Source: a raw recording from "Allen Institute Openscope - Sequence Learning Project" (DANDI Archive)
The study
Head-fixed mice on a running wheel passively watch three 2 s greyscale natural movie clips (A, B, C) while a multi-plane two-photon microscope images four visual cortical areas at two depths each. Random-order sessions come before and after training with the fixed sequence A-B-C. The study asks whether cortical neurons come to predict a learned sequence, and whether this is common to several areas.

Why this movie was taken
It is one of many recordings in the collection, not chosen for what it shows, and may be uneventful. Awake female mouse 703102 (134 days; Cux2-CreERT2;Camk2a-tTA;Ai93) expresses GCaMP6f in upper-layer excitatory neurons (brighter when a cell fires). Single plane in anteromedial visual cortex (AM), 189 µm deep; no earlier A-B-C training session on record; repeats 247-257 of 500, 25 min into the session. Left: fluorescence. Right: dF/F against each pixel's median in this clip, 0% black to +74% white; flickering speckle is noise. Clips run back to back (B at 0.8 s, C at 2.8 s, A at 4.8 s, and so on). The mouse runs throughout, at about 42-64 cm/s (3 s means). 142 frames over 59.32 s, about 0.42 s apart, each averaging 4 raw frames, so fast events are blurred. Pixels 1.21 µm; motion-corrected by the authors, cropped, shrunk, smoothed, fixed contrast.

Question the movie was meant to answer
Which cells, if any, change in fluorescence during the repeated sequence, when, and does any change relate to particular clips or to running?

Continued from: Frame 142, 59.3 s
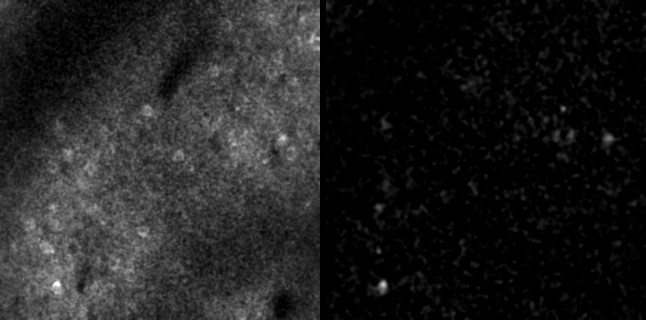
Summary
Layer 2/3 pyramidal neurons in AM receive visual, feedback and behavioural-state input, while inhibition probably keeps most of them quiet. When one bursts, calcium enters and GCaMP6f brightens its soma, and sometimes its dendrites as spikes back-propagate. The signal usually clears within about a second as calcium is pumped out.

Over ten cycles, activity passed between small sets of cells instead of rising across the population. Five strong positions were filled by the same neurons in every cycle: a late-A neuron (0.0 to 54.3 s) and its partner about one sample later, an early-B neuron (1.3, 7.2, 13.0, 19.4, 25.2, 31.1, 37.0, 43.3, 49.2 and 55.1 s), a ring-shaped cell at the B-to-C switch (2.9 to 56.8 s) and a late-C neuron (4.2 to 58.5 s). Weaker cells recurred at the A-to-B switch, mid-B and early C. Cells at A's onset were less regular. No sustained or network-wide change appeared: a slight brightening early in each B is nearly as large in vessel shadows as in neuropil, so it is mostly stray screen light.

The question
The movie answers this well for clip position. The early-B neuron rises within about 0.3 s of B's onset in all ten cycles. The ring-shaped cell's rise begins before C in every cycle (for example 8.4, 26.5, 32.4 and 56.4 s). The late-A pair fires 1.0-1.7 s into A, and the late-C neuron peaks 1.3-1.7 s into C. In other work, most neurons of AM and PM fire at set moments of a movie, whether or not the mouse runs [PMC10619982].

Steady running cannot explain bursts about every 6 s. Cells also recurred with the sequence in another recording of this mouse at rest, so running is not required. Its effect on response size is untested here: speed varied little, and nine whole cycles are too few. Fixed order leaves image drive and anticipation inseparable, and blurred sampling and saturation limit onset timing and amplitude.

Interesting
1. Dendritic calcium varies between bursts of one neuron. The early-B cell saturates with filled dendrites at 7.2, 31.1 and 49.2 s but with little at 25.2 and 43.3 s, sampled equally soon after B's onset. The late-A neuron fills its dendrites in strong bursts (36.2, 48.0 s) but not in weak ones (12.2, 30.3 s). Spike number or dendritic inhibition may differ, though small focus shifts or somatic saturation could mislead. Confidence is moderate; unsaturated volumetric imaging of soma and dendrites would test it.

2. Reliability differs between cells sharing a clip. Two separate cells with processes, about 50 µm apart, join the early-B neuron only in some cycles: one clearly at 7.2, 25.2 and 43.3 s, the other at 1.3, 31.6, 49.2 and 55.5 s, and neither at 13.0, 19.4 or 37.0 s. They may sit nearer threshold or depend more on internal state. Confidence is moderate; full-rate traces over all 500 repeats, with pupil size, would test it.

3. Response size varies while timing holds. Both late-A cells were weak at 12.2 and 30.3 s yet on time, and only the partner was weak at 54.3 s. A shared gain, partly private to each cell, could do this; in V1, movie responses are likewise fixed in time but variable in gain, there across weeks [PMC8397750]. Confidence is low to moderate; unsaturated single-trial amplitudes over many repeats would test it.

